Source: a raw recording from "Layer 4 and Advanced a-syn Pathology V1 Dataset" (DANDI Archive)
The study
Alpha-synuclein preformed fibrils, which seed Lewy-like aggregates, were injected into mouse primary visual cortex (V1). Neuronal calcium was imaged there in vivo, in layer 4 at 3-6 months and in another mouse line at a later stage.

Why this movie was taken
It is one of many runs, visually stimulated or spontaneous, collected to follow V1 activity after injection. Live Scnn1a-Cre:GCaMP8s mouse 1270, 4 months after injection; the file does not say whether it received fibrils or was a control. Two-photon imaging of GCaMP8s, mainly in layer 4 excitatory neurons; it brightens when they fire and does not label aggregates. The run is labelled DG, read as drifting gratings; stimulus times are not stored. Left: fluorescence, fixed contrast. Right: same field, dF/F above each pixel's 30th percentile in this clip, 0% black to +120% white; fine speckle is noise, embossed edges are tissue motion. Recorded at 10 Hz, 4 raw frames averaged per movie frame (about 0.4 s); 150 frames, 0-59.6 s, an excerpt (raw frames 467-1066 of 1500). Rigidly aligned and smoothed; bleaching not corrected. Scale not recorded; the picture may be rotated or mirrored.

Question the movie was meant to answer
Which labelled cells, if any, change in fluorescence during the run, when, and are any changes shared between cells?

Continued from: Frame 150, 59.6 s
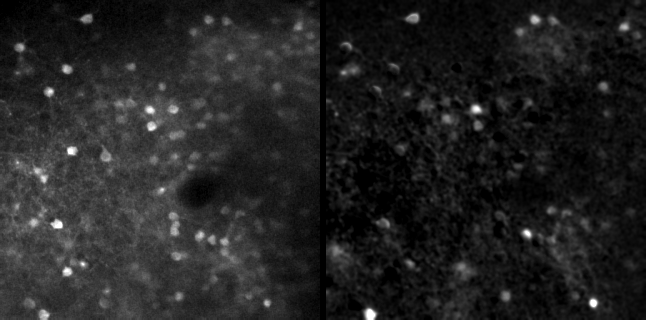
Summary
Excitatory neurons of visual cortex, mainly in layer 4, turn visual and local input into spikes. The resulting calcium entry brightens GCaMP8s, and the signal fades as calcium is cleared. Here activity passed continually among small, partly overlapping sets of cells. Scattered neurons were active at 0 s, and cells around the presumed vessel fired at 1.6-4.0 s. Two distant neurons rose almost together at 5.2-5.6 s, another such pair at 8.0-8.4 s, and upper-left neighbours at 11.2-12.4 s, three of them stepping up together at 12.0 s. One left-hand neuron burst near 17.6 s, 25.2 s and 46.4 s, and the cell touching it fired separately near 14.4 s and 38.8 s; both showed calcium in their dendrites, probably from back-propagating spikes. Two upper-left neighbours alternated at 36.0-42.4 s, edge cells followed at 42.8-44.4 s, a neuron below the vessel flashed at 52.0 s, and cells above the vessel fired in turn at 56.0-59.6 s. Some neurons stayed bright for seconds, suggesting repeated firing, while others made brief bursts. Beneath this, neuropil across the whole field rose and fell about every 4 s.

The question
The movie answers much of this. Many labelled neurons change, and the strongest events are clear: the upper-left and above-vessel pair at 5.6 s, the left-hand neuron with its dendrites at 25.2 s, the upper-left cell at 36.0 s against a falling background, the cell below the vessel at 52.0 s, and several separate somata at 59.6 s. Two kinds of sharing appear. Pairs or local groups share onsets, but partnerships often failed to repeat, and among about 45 cells followed no more than three started in the same frame, no more than chance would give. Neuropil changes are shared by all parts of the field. They are unlikely to be changes of excitation light, because bright, quiet somata change far less. Without stimulus times, the movie cannot show grating tuning. It also says nothing about alpha-synuclein, since treatment is unknown.

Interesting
1. Dendrites lost signal before their soma in several cells (upper-left neuron 5.6-6.4 s, one left-hand neuron 25.2-26.4 s, its partner 38.8-40.0 s, top-edge cell of the upper-left group 30.8-31.6 s). Thin processes may clear calcium faster, or somata may keep firing. I am confident of the order, less of the cause. Faster imaging paired with electrical recording would test it.

2. A strip of processes between two somata lit up near 26.4-27.6 s and again at 32.0-33.2 s, before the cells diverged. The second time it appeared while neuropil was still high, so a dim background does not explain it. They may be connected or share input; confidence is low to moderate. Tracing the processes in a z-stack and stimulating one cell while recording the other would test this.

3. Neuropil follows a 4.0 s rhythm, with drops just after each multiple of 4 s (for example 4.4, 8.4, 12.4, 36.4, 44.4 and 52.4 s). The rhythm explains about 40% of its variation. Three other grating runs, including another from this mouse, also carry 4 s structure, while two spontaneous runs do not show it. A repeating stimulus is therefore the likeliest cause; in layer 2/3 of mouse V1, neuropil follows drifting gratings more reliably than somata (PMC5519560). Cell onsets lean weakly toward the same phase. Stimulus, running and pupil records would settle it.

